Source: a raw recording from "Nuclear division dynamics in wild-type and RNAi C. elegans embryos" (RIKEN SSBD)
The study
A collection of 3D time-lapse recordings of early C. elegans embryos, either wild type or with one gene silenced by RNAi, made to measure nuclear division dynamics. The same record also lists a second par-3 embryo and four wild-type (N2) embryos.

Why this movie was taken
It is one recording of many, of one embryo after RNAi of par-3 (F54E7.3), and was not chosen for what it shows. Imaging is label-free DIC, so there is no fluorescent marker. The six panels are six focal planes of the same embryo, 3.5 µm apart, in reading order, so a nucleus can pass from one panel to the next. Scale is 0.158 µm per pixel. There are 178 frames, 40 s apart, from 0 to 118.0 min of recording; time since fertilisation is not recorded. Anterior is not marked. Frames were shrunk and each divided by its median brightness, so overall brightness changes over time are not informative. 24 frames are missing and appear black; these gaps are not biological events.

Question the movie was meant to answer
When, where and in what order do nuclei divide in an early embryo after par-3 RNAi, and how do they move between divisions?

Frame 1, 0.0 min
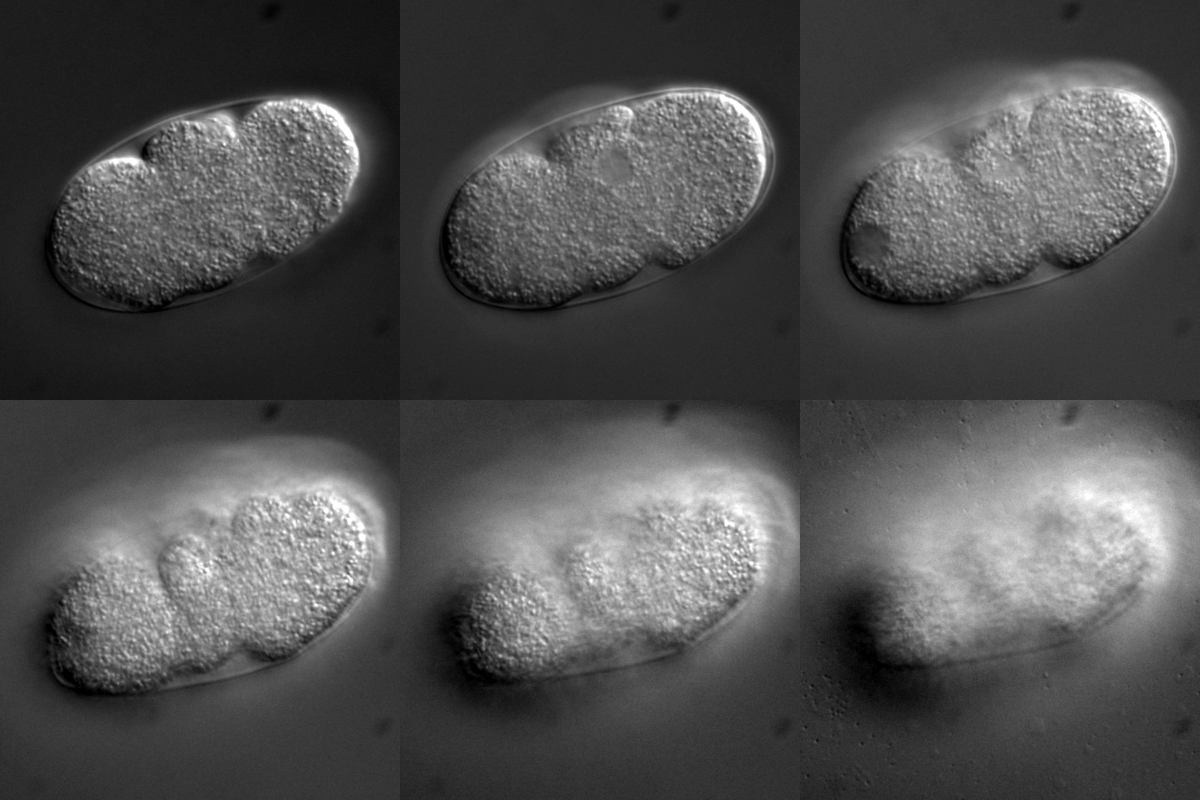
This is a one-cell C. elegans embryo inside its eggshell, before the first mitosis. In DIC, yolk granules make the cytoplasm grainy, and nuclei appear as smooth areas that exclude them. Normally, a cue from the sperm centrosomes drives actomyosin cortical flow away from the future posterior. PAR-3, with PAR-6 and PKC-3, then occupies the anterior cortex and keeps PAR-1 and PAR-2 posterior. This polarity pulls the first spindle off-centre, giving a larger AB cell that divides before the smaller P1, whose spindle rotates onto the long axis. In other work, loss of par-3 makes the first division nearly equal, the second nearly synchronous, and both second-division spindles often rotate. The recording can test for these defects, although the strength of this knockdown is unknown.

Two pronuclei are still apart: one lies against the cortex at one pole, the other near mid-embryo beside a cortical bulge. The polar one is probably the sperm pronucleus, which would make that end posterior, and the other probably the oocyte pronucleus on its way to meet it. Deep indentations on both sides show that the cortex is contracting. The granular cytoplasm stays continuous between them, so these are probably ruffles and pseudocleavage rather than cytokinesis. Cortical contractility is therefore active, but furrowing alone does not reveal whether PAR polarity formed.

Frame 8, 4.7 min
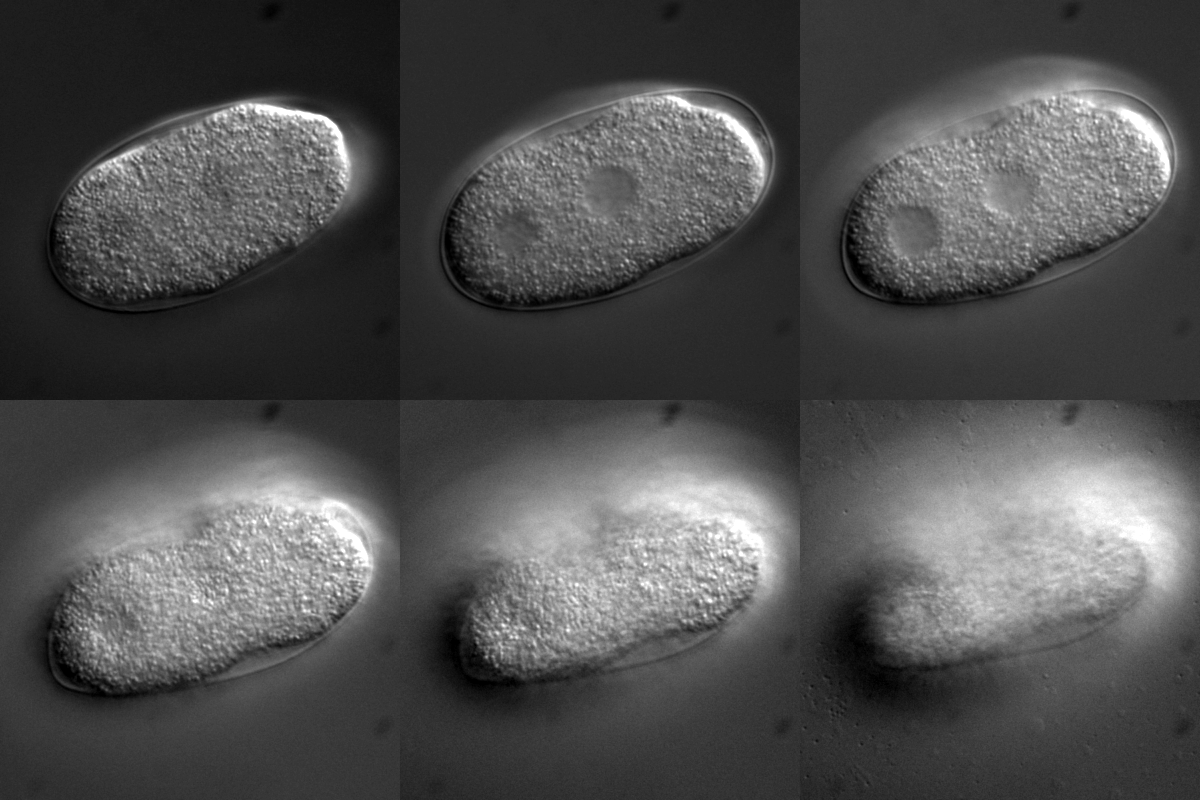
The zygote's two pronuclei are growing and moving closer while the cortex relaxes. The indentations shifted, with ruffles appearing near the pole opposite the presumed sperm pronucleus, then shallowed without dividing the cytoplasm; by 4.7 min the upper plane is nearly smooth, though a shallow waist remains in deeper ones. This confirms ruffling and pseudocleavage, probably ending as actomyosin contractility falls before mitosis. The sperm-side pole itself stayed smooth throughout, consistent with its being posterior, but this does not reveal PAR distribution.

The polar pronucleus has left the cortex and moved roughly 7 µm inward. Its partner, expected to make most of the journey, has mainly shifted from beneath the bulge toward the long axis, staying near mid-embryo, and their separation falls from about 25 to 17 µm. Relaxation of the bulge may contribute to that shift, while sperm centrosome microtubules and dynein probably draw the pronuclei together; neither is resolved here. Both granule-free areas have enlarged, as expected when nuclear import swells pronuclei before mitosis. They have not met, so the meeting site remains open.

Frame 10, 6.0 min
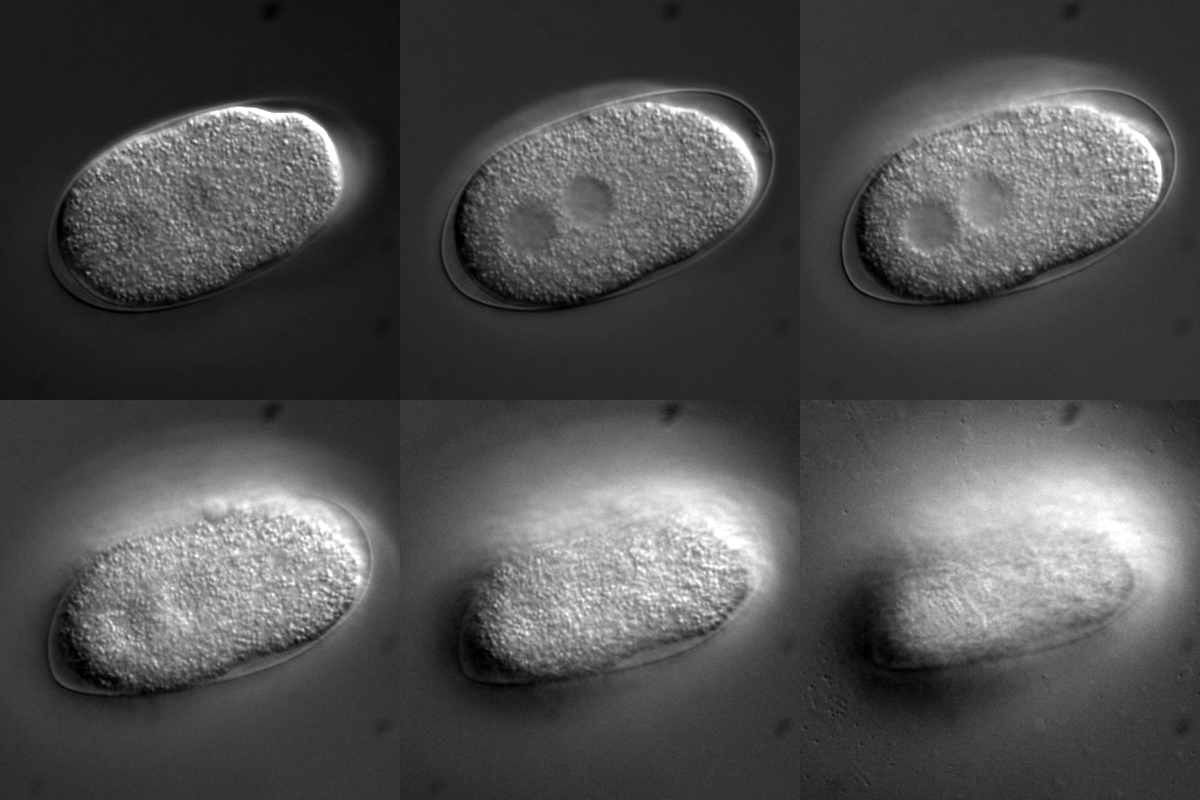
The two pronuclei are now coming together quickly in the presumed posterior third of the zygote. Their centre-to-centre distance falls from about 16–17 to 10 µm, with the larger drop in the later 40 s, leaving only a thin strip of granules between them. The presumed oocyte pronucleus now travels further (roughly 4 µm) than its partner (roughly 2 µm). This late acceleration fits dynein on the oocyte pronucleus walking along sperm-aster microtubules toward the centrosomes, although the asters are not resolved. It also strengthens the assignment of sperm and oocyte pronuclei. A posterior meeting site is normal too, so it does not show whether par-3 was lost.

The zygote is also shortening and rounding up, pulling away from the eggshell at both poles. Its waist, still present in the deeper planes at 4.7 min, has now nearly gone there too. Pseudocleavage has probably relaxed, letting cortical tension even out the shape.

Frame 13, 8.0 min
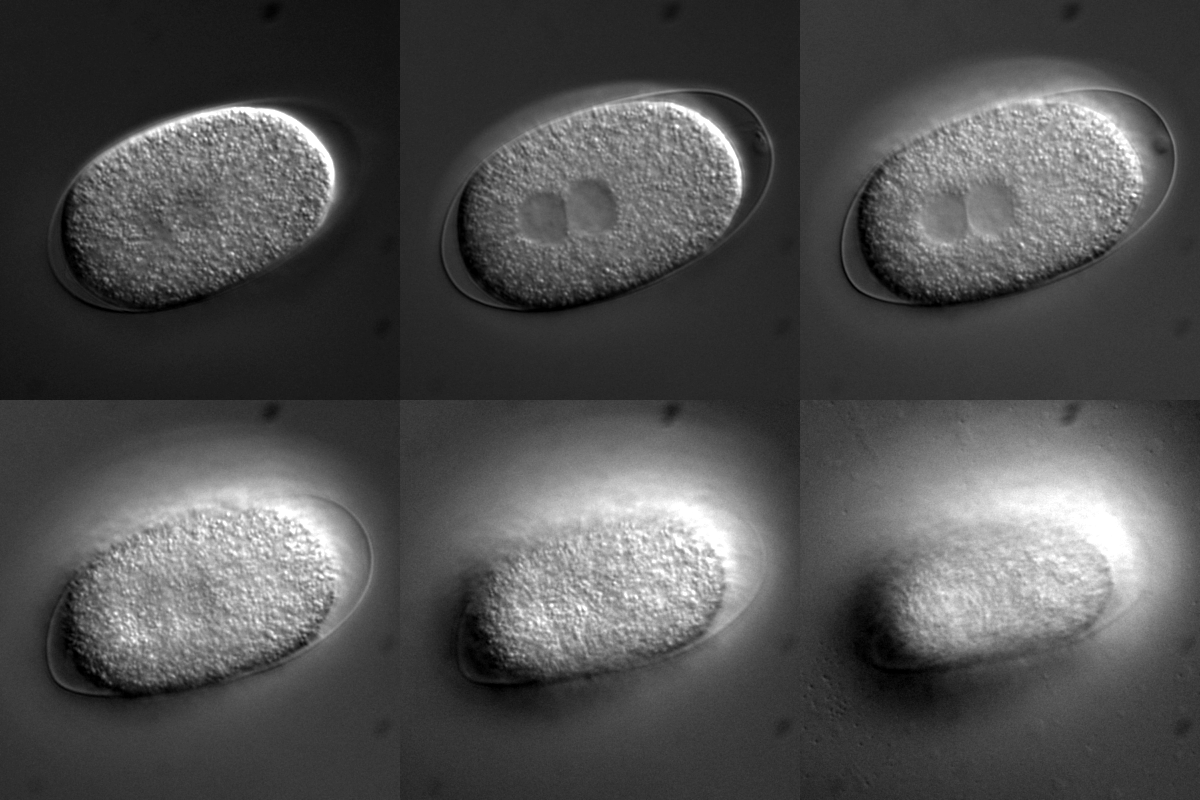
The sperm and oocyte pronuclei have met, probably because dynein drew the oocyte pronucleus along sperm-aster microtubules until the two envelopes touched. By 7.3 min little or no granular cytoplasm separates them in at least one plane. By 8.0 min they press together along a flat interface, with centres about 7 µm apart. Both outlines and the line between them remain sharp, so the envelopes appear intact: this is apposition, not fusion or mitosis.

The pair lies roughly 35–40% of the cell length from the presumed posterior pole. The sperm pronucleus made most of the net inward movement here, about 2 µm, so centration may be starting, although retraction of the anterior end also brings the pair closer to the cell's middle. In normal embryos the centrosomes sit at opposite edges of this interface, which would place them across the long axis and require rotation before spindle assembly; they are not resolved here.

The last anterior notch has smoothed away, consistent with further cortical relaxation. None of this yet tests PAR-3 loss.

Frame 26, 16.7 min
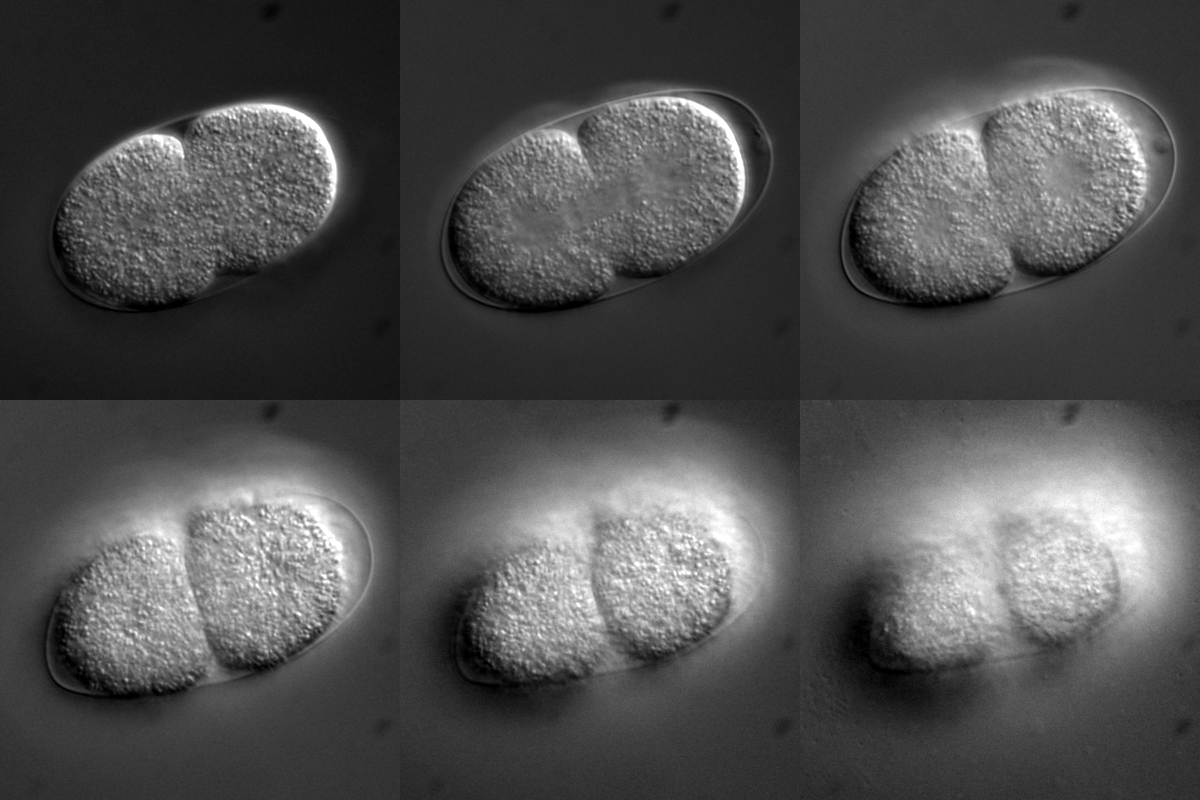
The embryo has gone through its first mitosis and is now in cytokinesis, cutting itself nearly in half. The joined pronuclei first move about 8 µm inward, reaching mid-cell by 9.3 min and sitting slightly past it, toward the presumed anterior, by 10.7 min. As they do so the pair pivots in depth: from lying side by side along the axis, the oocyte pronucleus comes to overlie the sperm pronucleus in successive planes. In normal embryos the complex centres while turning about 90°, which lines the centrosomes up with the long axis (PMC2686839); dynein pulling on astral microtubules probably drives both movements. Both outlines are sharp at 10.7 min, blurred at 11.3 and gone by 12.7 min, so the envelopes have broken down. At 16.7 min two granule-free centres, probably the spindle poles, lie about 20 µm apart along the long axis, joined by a smooth midzone.

No furrow shows at 15.3 min; at 16.0 min one side notches, and 40 s later the furrow is deep and spans the deeper planes. It bisects the cell near 50% of its length, whereas wild type usually leaves a larger anterior AB. This is the first evidence consistent with PAR-3 loss, since par-3 mutants have uniformly high cortical GPR-1/2 after metaphase (PMC2686839) and so probably balanced pulling, but division timing must test it.

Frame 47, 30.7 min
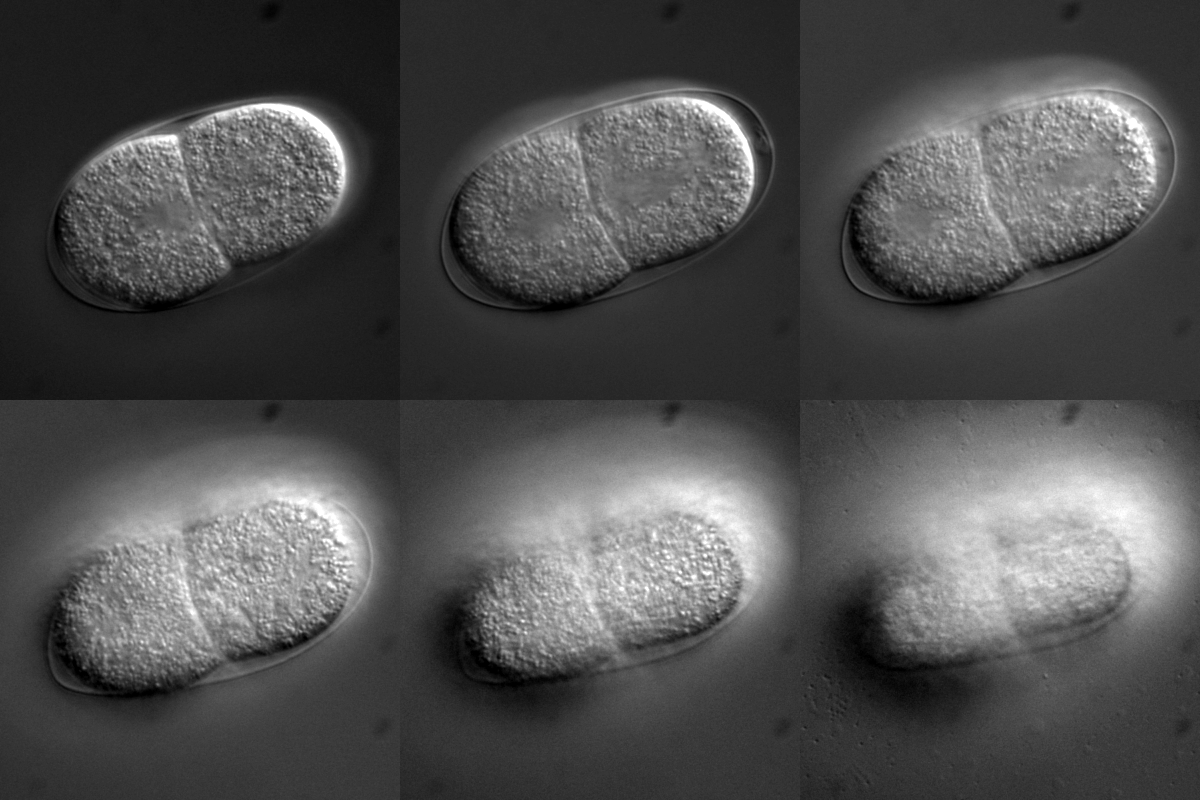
The embryo has completed cytokinesis and brought both daughters back into mitosis. By 18.7 min a membrane separates them, and small nuclei have reformed on the side of each cell facing the new contact. By 21.3 min they are rounder and nearer the cell centres, then swell until about 26–27 min as nuclear import probably refills them for DNA replication. The two nuclei are similar in size, in keeping with the near-equal cut.

The anterior nucleus already tapers toward a spindle shape at 28.0 min, while the posterior one is still round; the posterior follows at 28.7 min and both outlines are lost by 29.3 min. The lag is therefore about 40 s. This is shorter than the roughly 1–2 min seen in two wild-type embryos of the same study, but by only a frame or two, so it supports par-3 loss weakly. Equal cell size alone would also shrink the lag (PMC7972452). The cell by the wider eggshell gap, probably anterior, has lengthened with a granule-free spindle region along the embryo's axis. In its neighbour, clear areas shift position between planes, suggesting a spindle tilted in depth. A long-axis spindle in the anterior cell, where AB's is normally transverse, would strengthen the case for lost PAR-3, but the next cleavage planes must confirm it.

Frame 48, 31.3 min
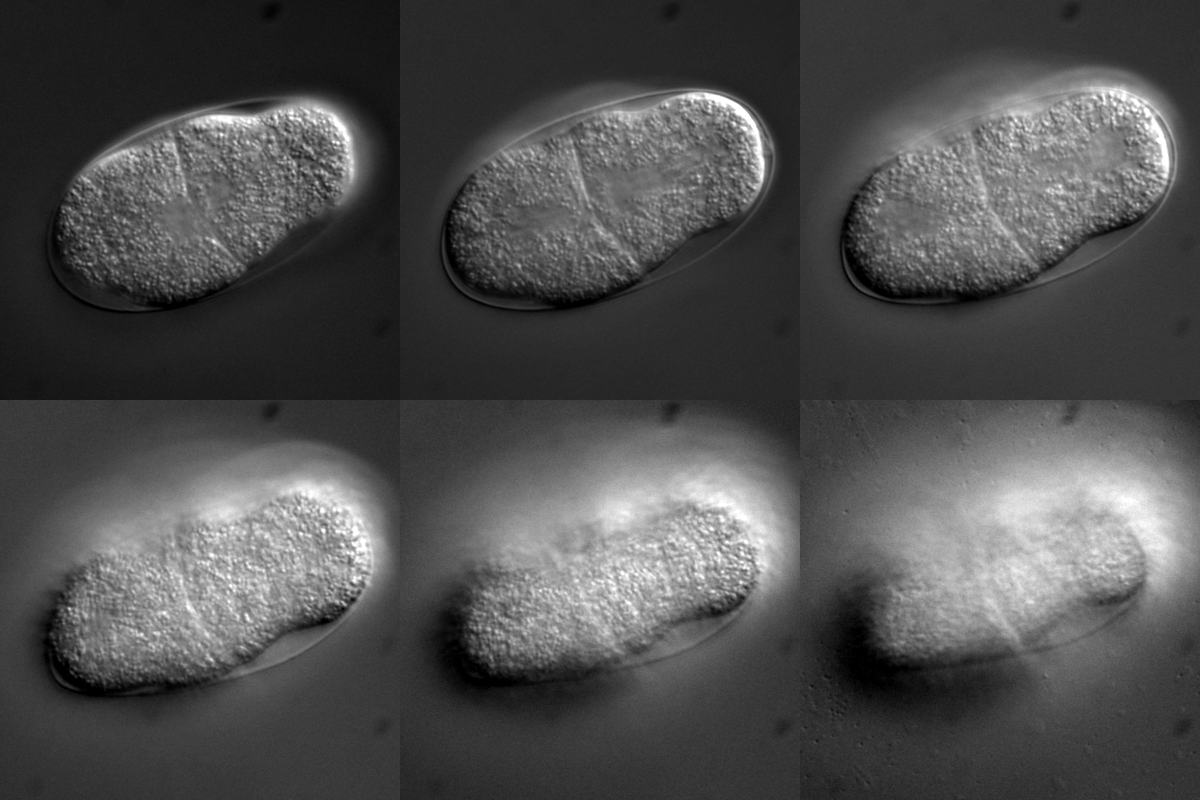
Both daughters are now in anaphase, elongating their spindles, and the presumed anterior cell has started cytokinesis. Within 40 s that cell has lengthened into the gap at its eggshell pole and indented on both sides near its middle, across a granule-free spindle that spans much of its length. Astral pulling probably separates the poles, while midzone and astral signals activate RhoA and actomyosin at the cell's equator. The cleavage plane therefore lies across the embryo's long axis, confirming a longitudinal spindle where AB's is normally transverse.

Its neighbour's spindle has also stretched: its two clear ends, one near the cell contact and one further away in a deeper plane, have moved apart in projection from about 9 to 13 µm. The spindle is thus mainly longitudinal but tilted in depth. With no furrow yet, this cell probably trails slightly. Two longitudinal spindles in near-synchronous anaphase strengthen the case for PAR-3 loss, although the exact lag remains unmeasured.

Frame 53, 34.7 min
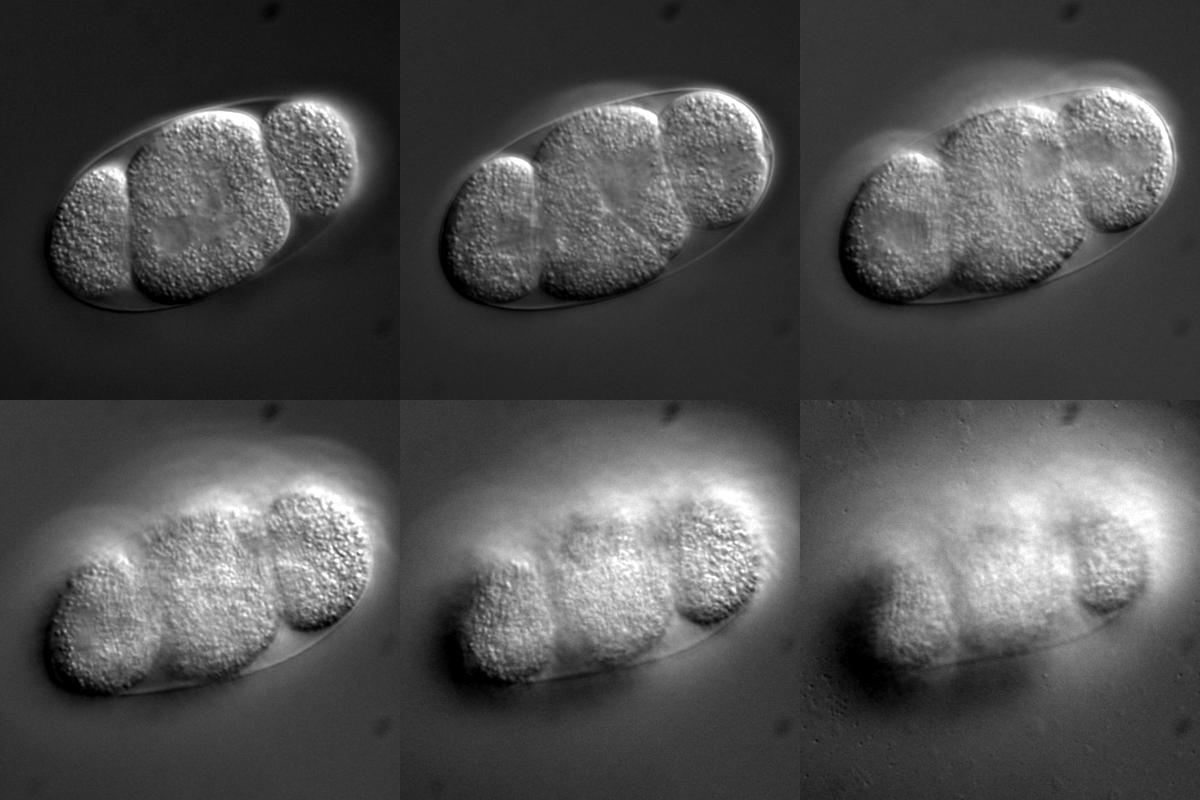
The embryo has divided both daughters crosswise almost together, producing four cells in a row along its long axis. The presumed posterior daughter had no furrow at 31.3 min. By 32.7 min it was deeply cleft, with its contractile ring closing from one side: a boundary already crossed the deeper planes while the upper planes were still joined. In both cells the furrow apparently closed last around the spindle midzone. Furrow onset differed by less than 2 min, and both cleavage planes lie across the embryo, so both spindles divided longitudinally. This row, instead of the wild-type rhombus, matches the rotated-spindle phenotype known from par-3 loss, probably because both cortices now let the spindle rotate or tilt lengthwise.

By 34.0–34.7 min, clear round areas, probably reforming nuclei, flank both new contacts. They lie in different planes, so the row is tilted in depth. The two inner cells press together, probably squeezed by the shell, and their older contact is now oblique and hard to trace.

